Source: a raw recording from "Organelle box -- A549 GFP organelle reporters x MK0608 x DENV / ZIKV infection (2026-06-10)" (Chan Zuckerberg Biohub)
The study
Live A549 human lung adenocarcinoma cells, each well carrying one GFP organelle marker and one mCherry virus reporter, are filmed with or without virus and with either MK-0608, an inhibitor of viral genome replication, or its solvent DMSO. With this marker the wells are uninfected or Zika-infected, each with drug or DMSO.

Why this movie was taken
It is one of 16 fields of the Zika-infected well given 30 µM MK-0608, collected as part of the drug and infection comparison; it was not chosen for what it shows. Top left: GFP-G3BP1, a stress granule marker (maximum projection, which may not span the whole cell depth). Top right: label-free phase, one plane. Bottom left: mCherry pAL17, a ZIKV translocation sensor; from general knowledge, such sensors are anchored in the endoplasmic reticulum and move into the nucleus once the viral protease cuts them. Bottom right: merge, GFP green, mCherry magenta. Spinning-disk confocal, 0.352 µm per pixel, 4 frames at 0, 6, 12 and 18 h after the first. Filming began a few hours after virus was added; dose not given. Gamma 0.7, fixed contrast; bright parts can saturate. No bleaching, drift or focus correction. Cells can move, divide or detach unseen between frames.

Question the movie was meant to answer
In Zika-exposed cells given MK-0608, do the distributions of G3BP1 and the virus sensor, or the cells' appearance, change over 18 h, and how do they compare with the DMSO and uninfected wells?

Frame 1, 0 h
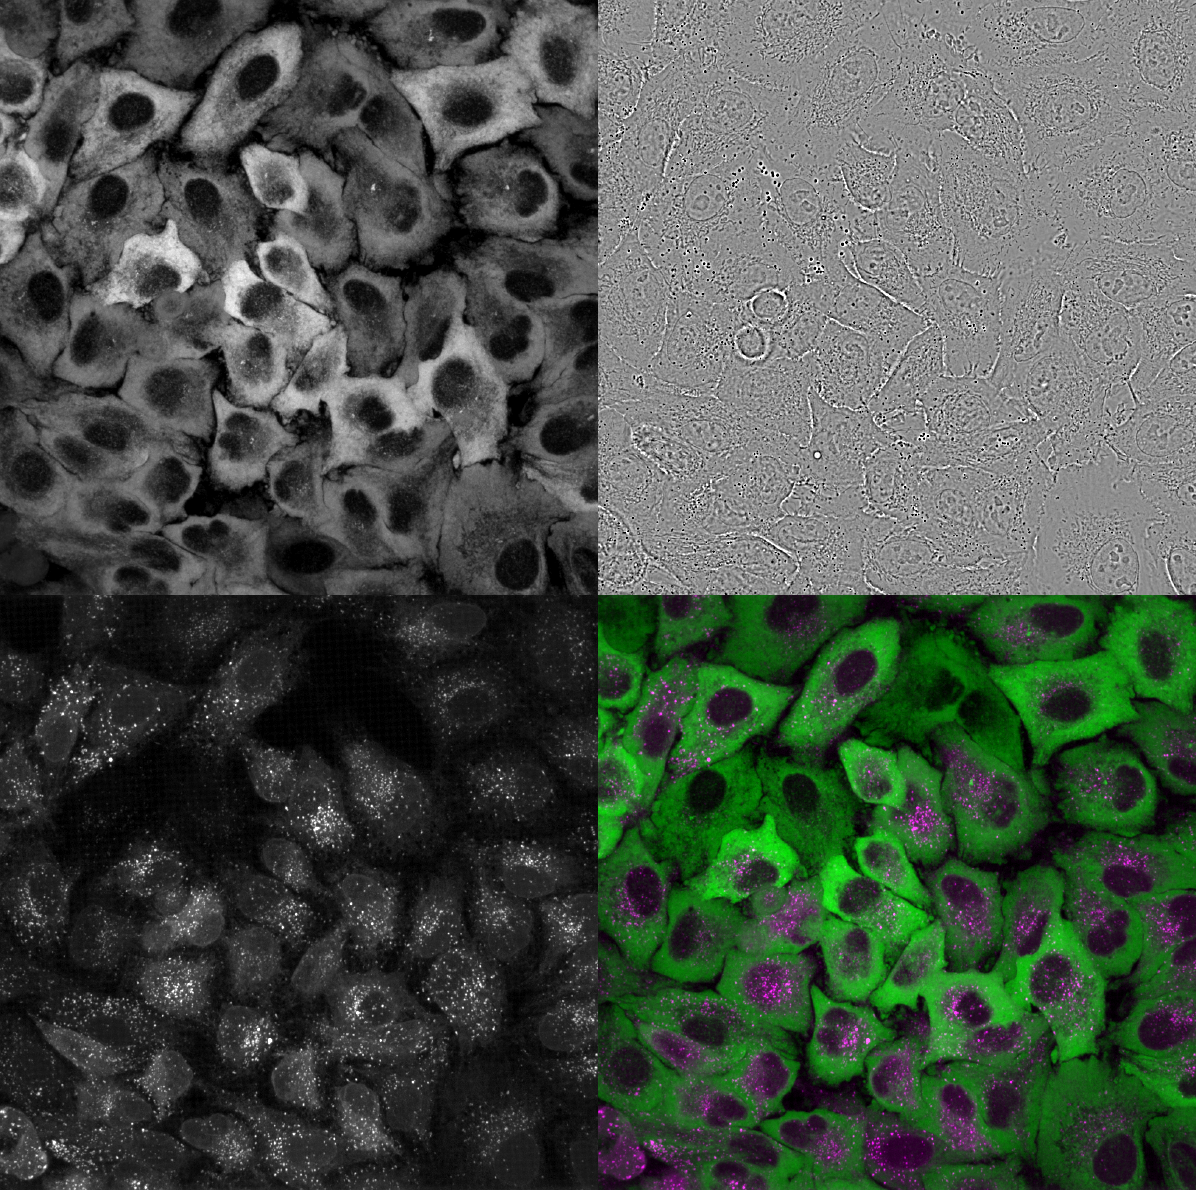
These are A549 lung epithelial cells in a nearly confluent sheet, exposed to Zika virus a few hours earlier and treated with MK-0608. Zika's RNA genome is translated at the ER into a polyprotein, which the viral NS2B-NS3 protease helps cut. MK-0608, a nucleoside analogue, blocks the viral polymerase, so protease should stay scarce and most sensor should remain uncut, outside the nucleus. G3BP1 is an RNA-binding protein that condenses with stalled mRNAs into stress granules when translation initiation is blocked; Zika is known to restrain this response (PMC6613768).

At this point the cells look largely unstressed. G3BP1 is spread through the cytoplasm and excluded from nuclei, with only sparse small foci, no more than in uninfected wells. Its level varies between neighbours, probably reflecting expression differences. The sensor has a dim diffuse pool with a rim around many nuclei, as expected for ER and nuclear envelope, and brighter puncta clustered beside the nucleus. Uninfected cells carry the same puncta, so they belong to the reporter, perhaps as mCherry in lysosomes. Nuclear signal is faint and no cell shows clear strong accumulation. A few cells have almost no sensor and cannot report infection. Most cells are flat and spread. Two adjoining rounded bodies about 12 µm across still hold G3BP1 and sensor, so they may be new daughters or loosely attached cells as well as dying ones. A larger round cell at the field's edge has G3BP1 throughout and sensor pushed away from a dark centre, probably a mitosis. Infection itself cannot be judged yet.

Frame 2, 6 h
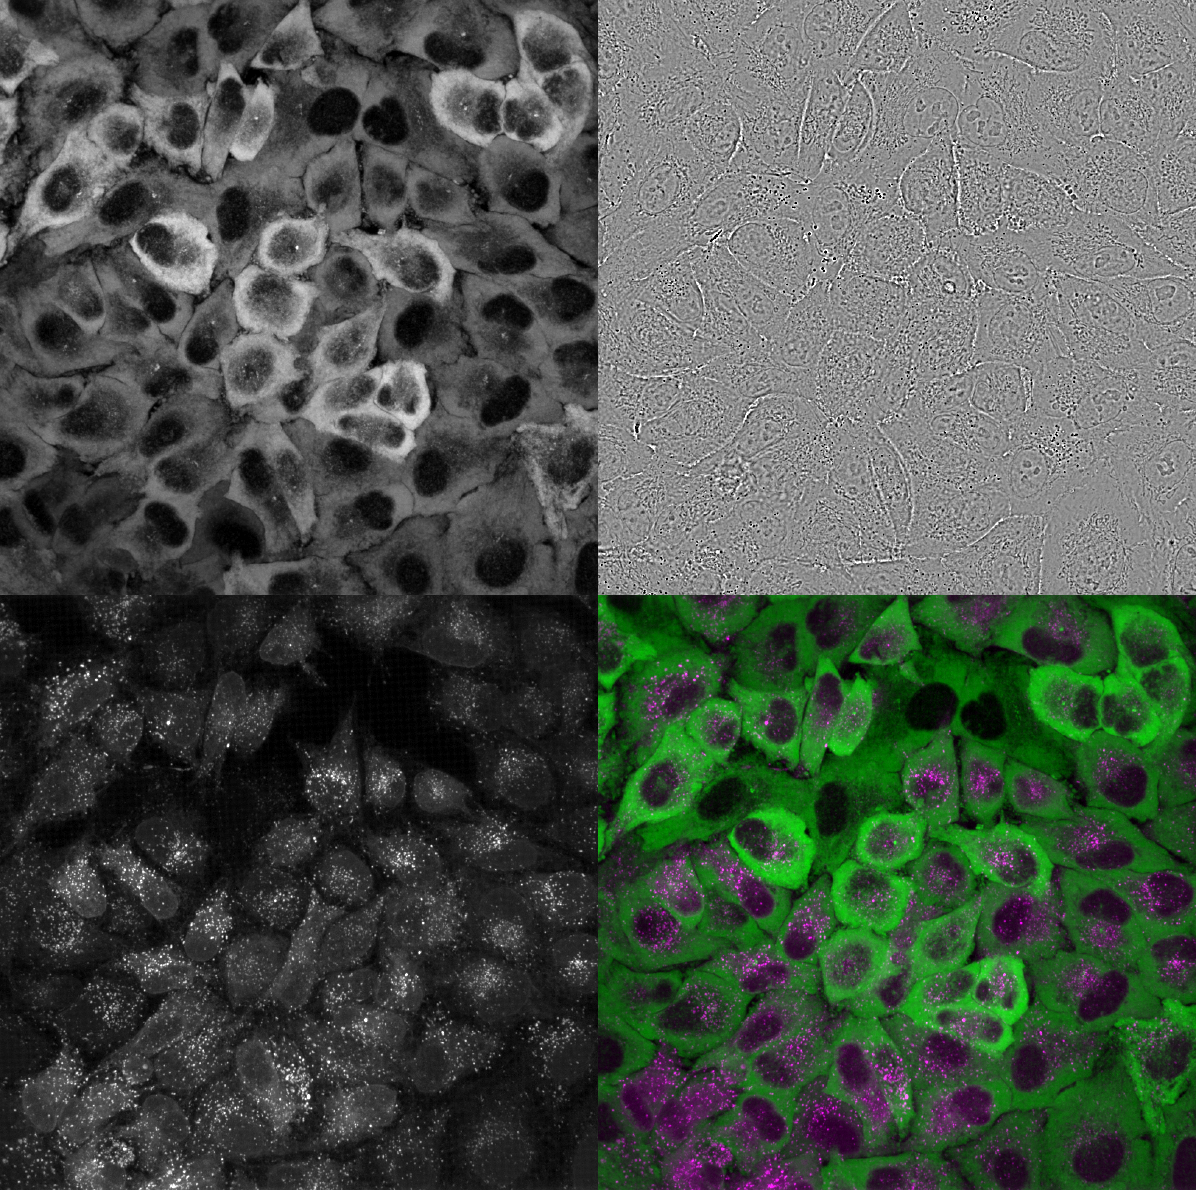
The cells remain healthy and motile, with no sign yet of productive infection. The sheet has rearranged and packed together, with neighbours spreading or moving into many of the gaps between them, so most individual cells cannot be matched across the 6 h. Several compact, G3BP1-rich cells now sit in tight groups; some may be daughters of unseen divisions, but migration could also bring them together.

G3BP1 is still spread through the cytoplasm, with only isolated foci, so translation has probably not been shut down in a way that drives widespread stress granule assembly. The sensor remains mostly in perinuclear puncta. Some nuclei show a faint haze, but similar nuclei were present at 0 h, and only about 9% of sensor-expressing nuclei exceed the uninfected range at either time, so this is not evidence of new cleavage. In two infected fields given only DMSO, 34-40% of nuclei are already above that range at this time, so there has been time enough for unrestrained virus to cut the sensor. The lag here fits MK-0608 keeping viral protease low, although fewer infected cells in this field could look the same. The two rounded bodies are no longer visible; they may have detached, drifted away or reattached.

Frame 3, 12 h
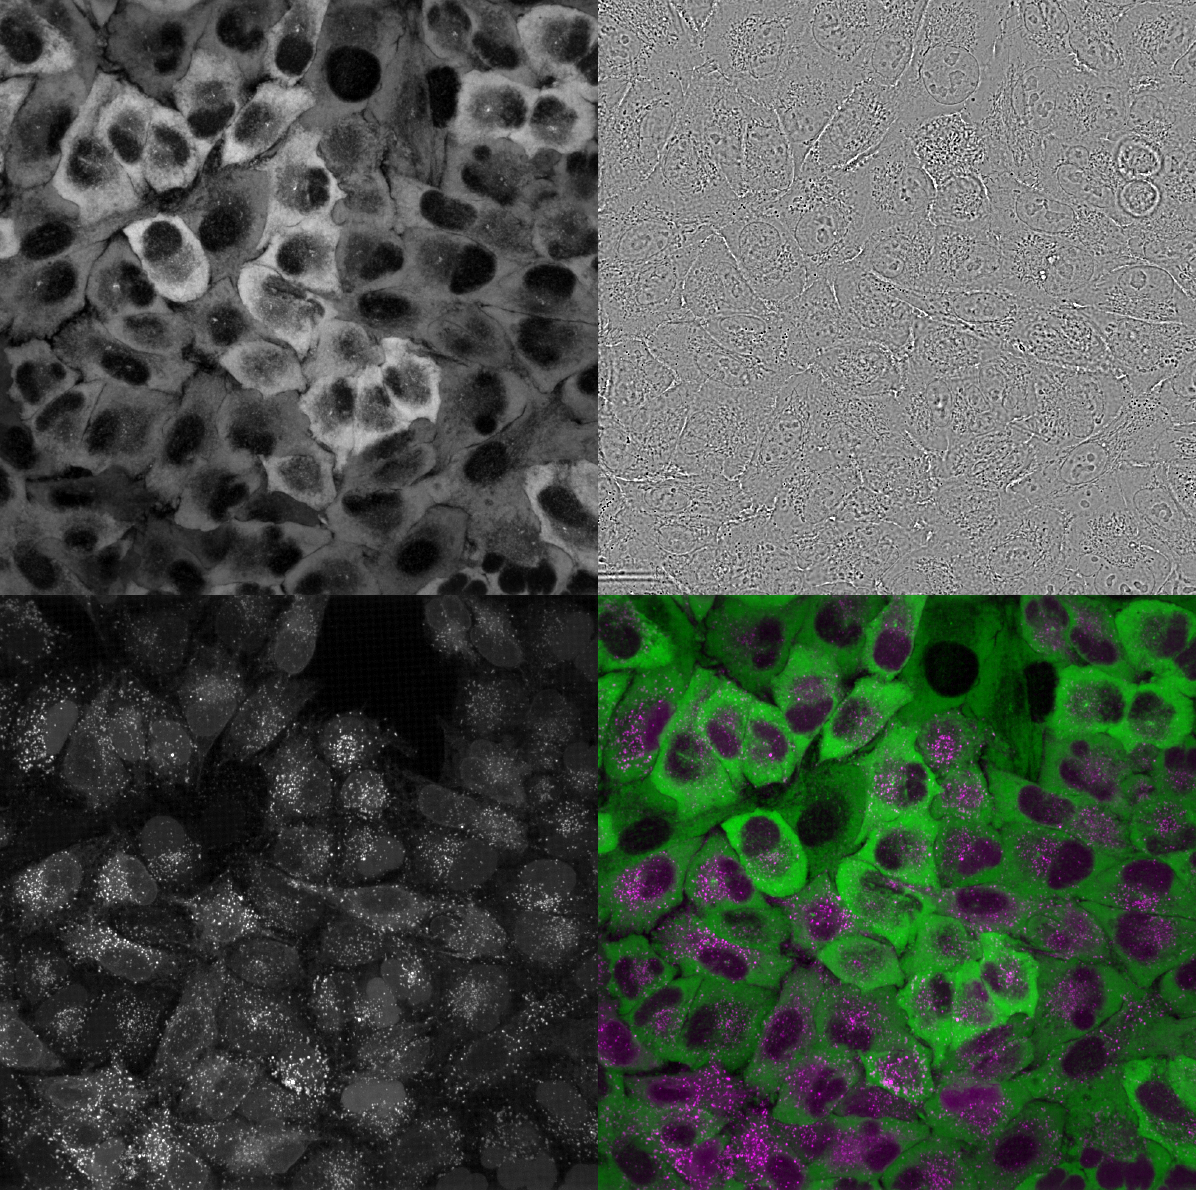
The sheet remains intact and dynamic, while the sensor gives its first clear redistribution in a minority of cells. A handful of nuclei are now smoothly filled with mCherry and brighter than their own cytoplasm; about 19% of sensor-expressing nuclei exceed the uninfected range, up from 9% at 6 h. Uninfected wells, with or without drug, show no such rise by this time, so general leakage or ageing of the reporter is an unlikely cause and viral protease is the likely one. Protease could come from incoming genomes, since MK-0608 blocks genome copying rather than that first translation, or from incomplete polymerase inhibition. In infected fields given only DMSO, 74-81% of nuclei are filled by now, so the response here is much weaker. Most sensor is still in perinuclear puncta, and the sensor-poor cells remain uninformative.

G3BP1 stays diffuse in the cytoplasm with only isolated foci, so there is still no broad stress granule response. A strongly expressing trio and a neighbouring bright cell probably persist from 6 h, suggesting stable expression differences between cells. Phase contrast shows two adjoining rounded bodies; each has G3BP1 around a darker, nucleus-like area, which favours daughters of a recent division over dying cells. Near one edge, a cluster of round G3BP1-poor compartments holds nucleoli and the smooth sensor haze, so these are nuclei or lobes of a nucleus, folded around a patch of sensor puncta. Lobed nuclei also occur in uninfected A549 cells, so the shape alone does not show infection.

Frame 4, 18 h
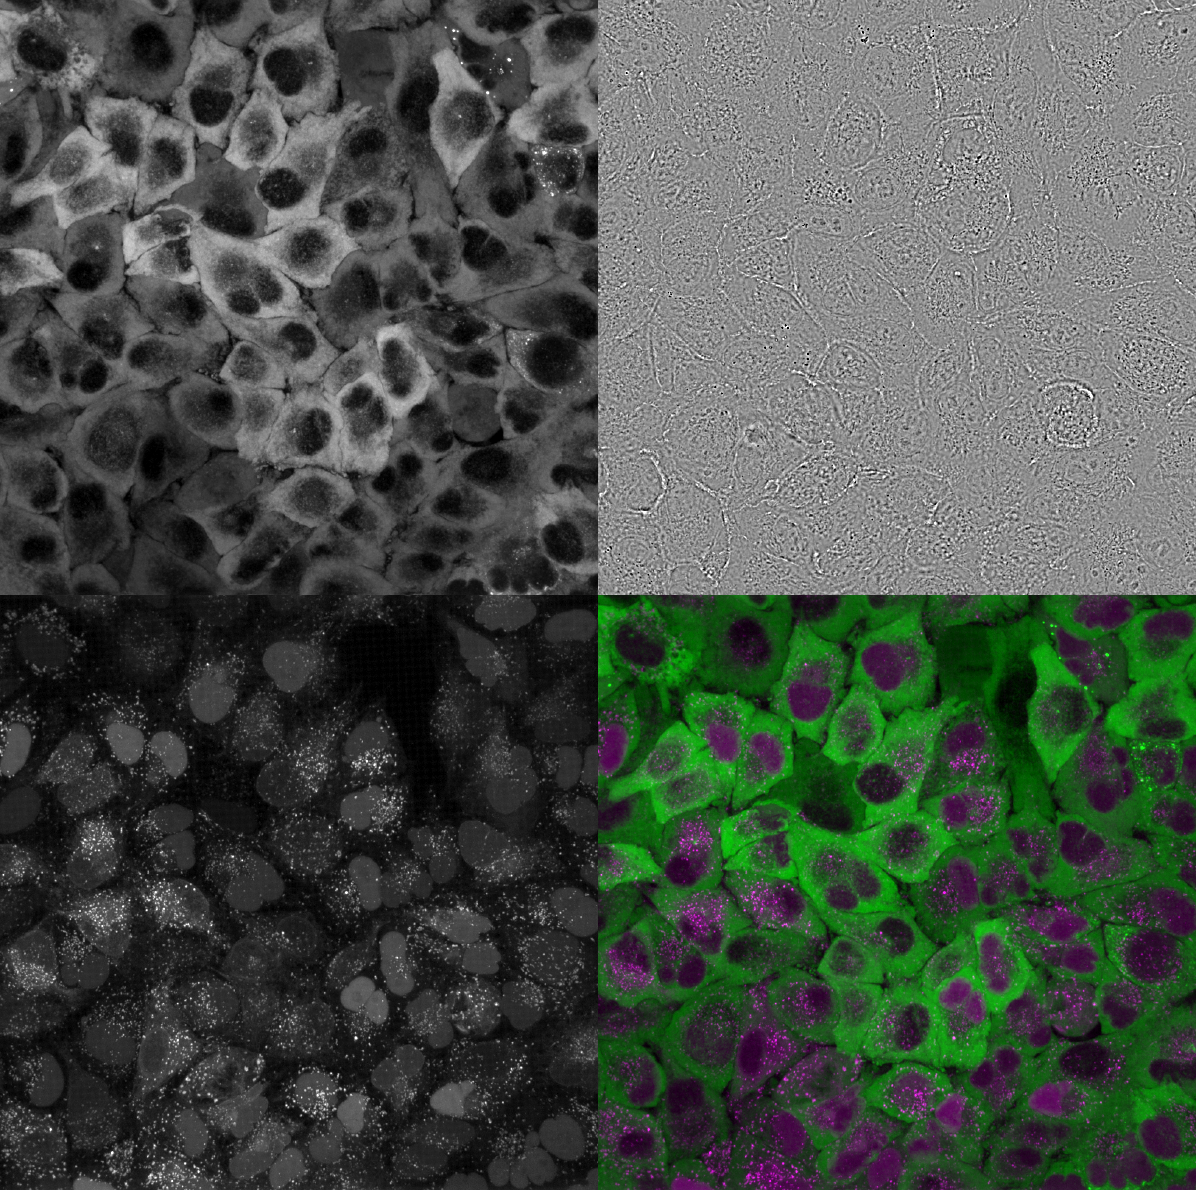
Sensor redistribution is now widespread: mCherry fills many nuclei smoothly, often brighter than the surrounding cytoplasm, including in the strongly G3BP1-expressing group that persists from 12 h. About 54% of sensor-expressing nuclei exceed the uninfected range, up from 19%, which weakens my starting expectation that most would stay outside the nucleus. Uninfected wells, with or without drug, stay flat over the same 18 h, so viral protease is the likely cause and slow leakage is unlikely. In infected fields given only DMSO, a larger share was filled already at 12 h, so MK-0608 probably delayed and weakened the response here without abolishing it. A second field of this drug-treated well reaches only about 11%, so the escape is uneven. Incomplete polymerase inhibition or slow build-up from incoming genomes could supply the protease; 50% inhibition of Zika takes about 5-15 µM in Vero cells (PMC4862633), so some copying at 30 µM is conceivable. Much sensor is still punctate, as it also is without virus, and the nearly sensor-free cells remain uninformative.

A few cells now carry numerous bright G3BP1 foci, probably stress granules formed as translation stalls; aggregates are an alternative. The two clearest foci cells also have sensor-filled nuclei, and one has unusually dim diffuse G3BP1, the pattern many cells show in the infected DMSO well. Uninfected cells do not develop it, so the foci look infection-linked. Most cells keep diffuse cytoplasmic G3BP1, so nuclear sensor does not require foci.

The sheet remains intact and still proliferates. A sensor-free cell holds a dark bar that excludes G3BP1, a metaphase plate seen edge-on, and a rounded cell has G3BP1 throughout with sensor excluded from a small central area, probably another mitosis. The lobed nuclei near the edge are now filled with sensor.

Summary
Zika RNA is translated at the ER, and its NS2B-NS3 protease would free the mCherry sensor to enter nuclei. MK-0608 should block genome copying, but not translation of incoming genomes. At 0 h, the A549 cells formed a nearly confluent sheet. G3BP1 was spread through the cytoplasm, and the sensor was in perinuclear puncta plus a dim ER-like pool, with faint nuclear signal. By 6 h the cells had moved and packed together, with no clear sensor redistribution. At 12 h a minority of nuclei had filled with sensor, and by 18 h about half had, although puncta persisted. Uninfected wells showed no such rise, so viral protease is the likely cause. G3BP1 stayed diffuse in most cells; only at 18 h did a few carry many bright foci. The sheet remained intact, and a metaphase plate at 18 h shows that some cells still divide. Other rounded cells could reflect division or death, so viability was not measured directly.

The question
The sensor distribution changes. The share of sensor-expressing nuclei above the uninfected range is about 9% at 0 and 6 h, 19% at 12 h and 54% at 18 h. In one uninfected field each with drug and DMSO it stays at or below 13% without a trend. In two infected DMSO fields it is 34-40% at 6 h and 74-81% at 12 h, so this field lags by roughly 6-12 h. This suggests that MK-0608 delays and weakens the response without abolishing it. A second field of the same drug well reaches only about 11% at 18 h, so the escape is patchy. G3BP1 shows no widespread stress granule assembly here, whereas bright foci appear from 6 h in the infected DMSO fields, become common by 12 h, and do not develop without virus. Cells rearrange and become more crowded, without obvious widespread damage. The limits are one well per condition, few fields, approximate nuclear outlines and mostly untracked cells; the source of the late protease is not shown.

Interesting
1. At 18 h numerous G3BP1 foci appear in only a few cells. The two clearest have sensor-filled nuclei, but many cells with filled nuclei lack foci. Foci may therefore follow protease activity as a later or rarer step, since the infected DMSO well shows the same foci in many more cells. The order is moderately certain, the cause is not; aggregation is possible. Test by staining for eIF3 and viral RNA, and by adding cycloheximide, which should dissolve true stress granules.

2. Nearly sensor-free cells, some broad with large nuclei, recur in the same region throughout, and one is in metaphase at 18 h. Uninfected wells contain similar cells, so reporter silencing is likelier than resistance to virus; they may be polyploid. Recurrence is fairly certain, identity is not. Test with frequent tracking, DNA content measurement and viral antigen staining.

3. Clusters of round G3BP1-poor compartments near the same edge at 12 and 18 h contain nucleoli and fill with sensor, so they are nuclei or nuclear lobes. Two- to four-lobed nuclei occur without virus, but many-lobed, flower-like nuclei are prominent in the infected DMSO well at 12-18 h. Infection may add to the lobing, perhaps because flaviviruses gather ER beside the nucleus (PMC10754076); faulty mitosis is an alternative. Identity is fairly certain, cause is not. Test with lamin and viral RNA staining, counting lobes with and without virus and drug.

